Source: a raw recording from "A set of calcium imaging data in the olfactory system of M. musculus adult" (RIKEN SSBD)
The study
The authors use in vivo two-photon GCaMP imaging in adult mice to compare activity during nasal airflow (natural breathing, artificial sniffing or continuous flow) and during odors at several dilutions, in sensory neurons, their axon terminals and mitral/tufted cells.

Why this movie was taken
It is one of many recordings, here mitral/tufted cells of the olfactory bulb (dendrites in glomeruli, inferred) with amyl acetate 1:1000 and periodic airflow, one artificial sniff per 0.6 s (inferred). A matching recording uses continuous airflow. Both panels show the same 509 x 24 µm strip. Top: GCaMP fluorescence (variant not recorded), gray. Bottom: blurred dF/F against the 41-46 s mean; black no change, red +30%, yellow +80%, white +150% or more, blue -25%, cyan -50%. The 188 frames are 0.106 s apart, each the mean of 3 scans, so under six frames per sniff. They cover 41.0-60.8 s of a 315 s recording. Odor onset, first of six presentations, is put at about 48 s, inferred from other trials in the series; no stimulus or breathing trace exists. No motion or bleaching correction.

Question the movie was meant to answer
How does mitral/tufted cell calcium behave, in time and along the strip, during periodic airflow before and after odor onset?

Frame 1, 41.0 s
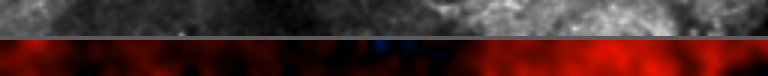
Mitral and tufted cells are the output neurons of the olfactory bulb. Each typically sends a primary dendrite into one glomerulus, where sensory axons that share an odorant receptor release glutamate onto its tuft. Periglomerular and granule cells inhibit these neurons, so their calcium can rise or fall. GCaMP reports that calcium, mostly entering with spikes and synaptic depolarization, and smooths it over a few hundred milliseconds. Sensory neurons also respond to the mechanical force of air, so each artificial sniff can drive the bulb without odor. The experiment will ask how amyl acetate adds to, reshapes or suppresses that airflow rhythm in different glomeruli.

Here, several seconds before the inferred odor onset, calcium is already uneven along the strip. A broad stretch of bright, finely textured neuropil, probably dendritic tufts of two or more glomeruli, sits above its own 41–46 s mean, by about 25% in the half nearer the strip's end and about 15% in the half nearer its middle. A smaller patch at the opposite end is raised by about 12%, while the dim tissue between is near its mean, with small spots slightly below. This probably catches an airflow-driven rise in a subset of glomeruli. Spontaneous activity, slow drift or tissue motion could look the same in one frame; recurrence every 0.6 s would favor airflow.

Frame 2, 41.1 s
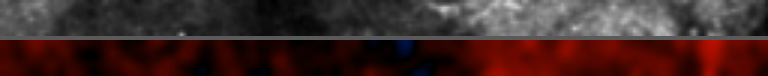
Calcium is already falling in part of the bright neuropil. Beside the dark gap near its far end, the tufts drop from about 25% above their mean to about 11% within 0.1 s. The half nearer the strip's middle has not started to fall and stays about 14% above its mean. The small patch at the opposite end slips from about 12% to 7%, and the dim tissue between them hardly changes. So the tufts beside the gap are losing excitatory drive first, as expected if a sniff-driven volley of glutamate release has ended there and calcium is being pumped out and buffered. Periglomerular inhibition could hasten the fall, but the movie cannot show it.

The narrow band of tissue just beyond the gap also stays high, near 20% above its mean. This uneven fall suggests that neighboring tufts, probably of different glomeruli, run on slightly different clocks within the same cycle. Movement in depth could add to any of these changes. One decline does not establish a rhythm.

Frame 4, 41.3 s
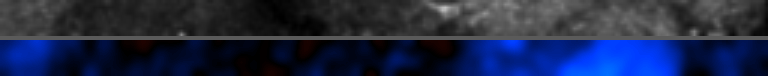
Calcium in the bright neuropil keeps falling and drops through its mean, with the deepest part, nearest the dark gap, reaching about 25–30% below it. This region crosses first. The inner part hovers near its mean at 41.2 s before following, and the tissue beyond the gap, including the late-falling narrow band, goes below only by 41.3 s. The opposite-end patch also sinks below its mean, while the dim tissue changes little.

The reference mean averages peaks and troughs, so a value below it need not mean inhibition: calcium clearance between volleys would suffice, though periglomerular inhibition could help. A peak-to-trough fall over about 0.3 s would fit half of a 0.6 s sniff cycle. The staggered order suggests that tufts, perhaps of different glomeruli, lose drive or clear calcium at slightly different times. Fine bright landmarks stay in place as the neuropil dims, so sideways motion is an unlikely cause; movement in depth remains possible.

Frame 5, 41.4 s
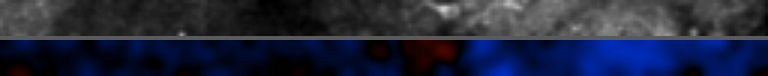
Calcium stops falling in most of the neuropil and begins to recover in places, so the strip seems to be passing through a trough. The tufts nearest the dark gap, which fell first and deepest, climb back to roughly 15% below their mean. The opposite-end patch returns almost to its mean, and the inner edge of the bright neuropil rises slightly above its own. The adjoining inner neuropil stays low, near 10% below, and the tissue beyond the gap has not yet turned.

An upturn within about 0.1 s of the low point suggests that glutamate release is resuming in some glomeruli, probably with the next sniff, since calcium clearance alone would not raise the signal. Relief from periglomerular inhibition could add to it. The tissue beyond the gap, late to fall, is also late to turn, which fits a phase lag between tufts. The changes are still small, however, and movement in depth could contribute; a full second peak is needed to establish the rhythm.

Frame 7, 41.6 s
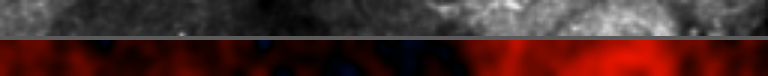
Mitral and tufted tufts take up calcium in a second surge, about 0.6 s after the first high point, as expected if the next sniff has released another volley of glutamate. Calcium nearest the dark gap jumps from roughly 15% below its mean to about 25% above within 0.1 s, then holds near that level at 41.6 s. This rise is steeper than the preceding fall, which fits fast synaptic and spike-driven entry followed by slower clearance and GCaMP unbinding.

The inner neuropil is only partly raised at 41.5 s and fills in by 41.6 s. The tissue beyond the gap is still near its mean at 41.5 s and rises modestly a frame later, repeating its lag and supporting different response timing between tufts, perhaps of separate glomeruli. The opposite-end patch rises just as early, to about 11%. The inner edge instead slips back to its mean, perhaps from different timing or slight motion at that sharp boundary. One repeat favors airflow, though breathing-linked movement in depth could also recur.

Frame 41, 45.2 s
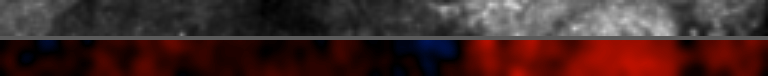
The mitral and tufted tufts are still locked to a cycle of 0.60 s, matching the inferred sniff rate. At 45.2 s, about six cycles on, calcium near the dark gap stands roughly 20% above its mean, a little less than at 41.6 s. It has just swung through about −26% at 44.9 s, and every cycle since 41.6 s has peaked between 20 and 28%, a steady pre-odor oscillation without build-up or fade. The inner neuropil and opposite-end patch follow with about half that swing.

Calcium still rises faster than it falls: near the gap it climbs from about −15% to +24% within one frame, but takes three frames or more to fall. This fits volleys of sensory glutamate followed by slower clearance. The staggered order also persists. The opposite-end patch keeps step with the tufts beside the gap, the inner neuropil trails them by about 0.02 s, and the tissue beyond the gap by about 0.06 s. A single shared depth movement would not easily produce those lags. In the matching continuous-airflow recording of this strip the rhythm is absent, so it depends on pulsed airflow. The dim tissue follows by only about 4%, perhaps from weakly driven tufts or out-of-focus neuropil.

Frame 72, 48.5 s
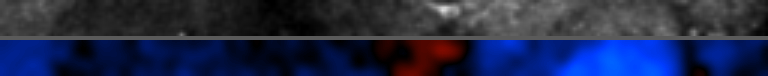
The mitral and tufted tufts keep their airflow rhythm through the inferred odor onset, with no clear amyl acetate response yet. In the latest cycle, calcium near the dark gap jumps from about −23% to +18% within one frame, peaks near +26% at 48.2 s, then takes three frames to fall back to about −26%. Peak and trough both match earlier cycles. Odor may not have reached the epithelium, or the true onset may be later. The tissue beyond the gap still lags by about 0.06 s.

A slower change has begun elsewhere. From about 46 s, calcium creeps upward at the inner edge and in the dim tissue beside it, and the edge averages 6–8% above its mean by 48.5 s. The inner neuropil gains about 5% while keeping its sniff-locked swing. At the edge this slow rise now hides most of the small airflow ripple, which is why it stays high while its neighbors are at their trough. This could be spontaneous activity or a slight change of depth; it starts too early and grows too gradually to be a clear odor response. The rest of the dim tissue dips only about 5% at the trough, no more than before, so shared movement has not grown.

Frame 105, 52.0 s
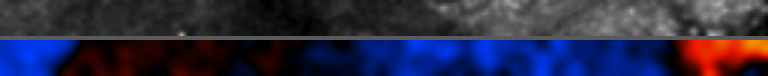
Mitral and tufted cells along almost the whole strip have just fired a large burst of calcium, probably as amyl acetate reached the epithelium, and by 52.0 s their tufts have gone separate ways. The airflow rhythm runs on until 49.2 s. The neuropil and opposite-end patch then leap to 75–105% above their means, and the dim tissue follows about 0.1 s later, reaching 150% or more. That tissue barely followed air, so its tufts probably belong to receptors strongly tuned to this odor. A second peak comes about 0.6 s later. The matching continuous-airflow recording also shows two peaks, so pulsed sniffs are not needed to make them.

The burst then fades at different rates. The neuropil beside the gap is back to its usual rhythm within about 1.5 s. The dim tissue is near its mean by 51 s. The opposite-end patch, inner neuropil and inner edge drop below theirs at 50.6–50.9 s and stay 10–15% low on average, with sniff ripple continuing in the first two. Reduced glutamate release, inhibition or afterhyperpolarization could do this; elsewhere, such suppression usually came with less glutamate [PMC8059884]. Beyond the gap, calcium climbs slowly to about 65% at 50.5 s and is still 25–45% up around 52.0 s. Its ripple now leads its neighbor by about 0.07 s, reversing the earlier lag, as stronger input might do.

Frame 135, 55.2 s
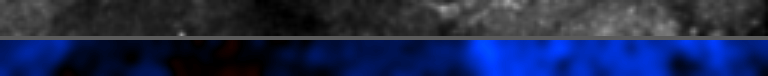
The tufts beyond the gap have lost their long response and entered a quiet state, probably because the odor pulse ended or the sensory neurons adapted. Their calcium, 25–45% above its mean around 52.0 s, returns to the mean by about 53.3 s and averages about 9% below it at 55.2 s, swinging only from about −14% to just under the mean. Their timing also resets: the ripple leads the neuropil beside the gap at 52.3 s, is level with it near 53 s and lags again by about 0.03 s at 54–55 s. The early phase therefore disappears with the raised calcium, as expected if odor drive produced both. Loss of odor drive alone should restore the full pre-odor rhythm, so lingering adaptation, inhibition or afterhyperpolarization may be blunting the response to airflow.

The neuropil beside the gap keeps its rhythm, rising from about −25% to +26% over two frames and falling back over three, so sniff-driven input persists. The inner neuropil still averages about 9% below its mean and peaks just at it. The opposite-end patch regains its mean at peaks from 52.3 s, and the inner edge recovers from about −13% to −5%, suggesting partial relief from suppression. The continuous-airflow recording shows the same dip and recovery at these places, which makes focal drift a weaker explanation.

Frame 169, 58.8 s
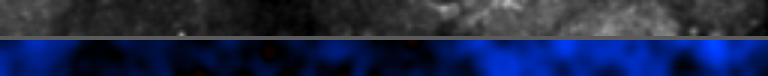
The mitral and tufted tufts change little over these seconds, so recovery from the odor is slow. Beyond the gap, calcium now swings from about 15% below its mean to just under it. The ripple has grown slightly since 55.2 s but is still smaller than before odor, around an average about 9% low. It lags the neuropil beside the gap by about 0.05 s, close to the pre-odor delay. This fits loss of odor drive with gradual relief from adaptation or inhibition.

The opposite-end patch reaches only 5–7% above its mean at its peaks and averages about 4% below, against peaks of 10–15% before odor, so its suppression is lifting but not gone. The inner neuropil remains lowest, averaging about 10% below its mean and peaking just at it, perhaps through lingering inhibition or weakened sensory input. Yet its ripple is nearly as large as before odor, so each sniff still reaches these tufts; what is lost is mainly the level from which they rise. The neuropil beside the gap still swings from about −26% to +25%, as it did before odor, which argues against uniform bleaching or a general loss of airflow drive. Local focal drift could still hold the inner neuropil low.

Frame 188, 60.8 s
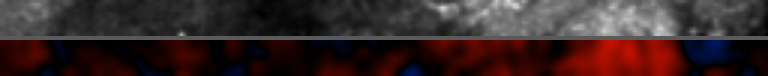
By the end of the clip, most mitral and tufted tufts are close to pre-odor behavior, so the odor-related change looks largely reversible. The inner neuropil, which only reached its mean at 58.8 s, now peaks about 9% above it; its troughs are beginning to lift too, and its average has risen from about −10% to −6%. The inner edge is back slightly above its mean, and the opposite-end patch peaks about 8% above. Calcium beside the gap still falls over three frames, from nearly +27% to about −25%, then rebounds to about +20%, mostly in one frame, as in its pre-odor cycle.

The tufts beyond the gap lag in recovery: they stay at their low, around −14%, a frame after their neighbors have turned, peak only near their mean and still average about 7% below it. Their odor response was the longest in the strip, though not the largest, so recovery time seems to follow how long tufts were driven rather than how strongly. The dim tissue, which responded most, has long been back near its mean. Since neighboring tufts recover, lasting bleaching or focal drift across the whole strip is less likely, though a local shift remains possible. Overall, airflow provides a shared rhythm, while amyl acetate changes its level and timing differently among probable glomeruli.

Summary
Mitral and tufted cells combine sensory glutamate with local inhibition, and GCaMP reports the resulting calcium. From 41 to 49.2 s, their probable tufts cycle every 0.60 s, rising in about 0.2 s and falling in about 0.35 s. Near the dark gap calcium swings about ±26%, in the inner neuropil ±15% and in the opposite-end patch ±13%, while the dim tissue moves only about 4%. This fits airflow-driven volleys followed by slower clearance.

From 49.2 s calcium surges along the whole strip in two peaks about 0.6 s apart. The sniff-following tufts rise first, to 75–105%; the dim tissue follows about 0.1 s later and responds most, at 150% or more. Beside the gap the burst is over by about 50.5 s. The inner neuropil, inner edge and opposite-end patch then fall below their means, while tissue beyond the gap peaks near 65% at 50.5 s, returns to its mean at about 53.3 s and then stays low. The rhythm beside the gap is unchanged afterward, and levels largely recover by 60.8 s, latest in the inner neuropil and beyond the gap.

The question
The movie answers it well for timing, less for cause. Before odor, calcium follows a shared 0.60 s rhythm, with the tissue beyond the gap trailing its neighbor by about 0.06 s. The matching continuous-airflow recording of the same strip has no such rhythm, so it depends on pulsed airflow; mechanosensitive sensory neurons are a likely source [PMC7378796], though airflow-driven movement in depth is not fully excluded. A probable amyl acetate response begins at 49.2 s, about a second after the inferred onset. The continuous-flow recording shows a similar burst, double peak, suppression and prolonged response beyond the gap, so these follow the odor and do not require sniff pulses. The burst is smaller there in the sniff-following tufts but nearly as large in the dim tissue. With one trial of each, no stimulus or breathing trace and no anatomical marker, odor timing and glomerular identity remain inferred.

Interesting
1. Airflow and odor favor different tufts. The dim tissue barely follows air yet gives the largest odor response, while the tufts beside the gap follow air best and return to their usual rhythm soonest. Receptors may differ separately in mechanical and odor sensitivity. I am confident of the difference, less of the cause, because a low resting signal inflates percent change. Imaging sensory terminals of the same glomeruli under air and odor would test it.

2. The inner neuropil's burst gives way to roughly nine seconds of lowered calcium with its ripple nearly intact. Sensory adaptation, periglomerular inhibition or afterhyperpolarization could lower the level without abolishing airflow drive. Other work is divided: suppressed mitral/tufted calcium nearly always came with less glutamate [PMC8059884], yet suppression survived a block of presynaptic GABA-B inhibition [PMC8578712]. Imaging glutamate and calcium together, with GABA receptors blocked locally, would separate input from inhibition.

3. Tissue beyond the gap trails its neighbor by about 0.06 s before odor, leads by about 0.07 s at 51–52 s, and slips back through zero near 53 s as its calcium returns to the mean. Odor drive may advance glomerular phase, a possible timing code; mitral cells are known to advance their phase when excited by odor [PMC7378796]. Confidence is moderate, since the shift is about one frame and comes from one trial. Faster imaging across concentrations and all six presentations would test it.

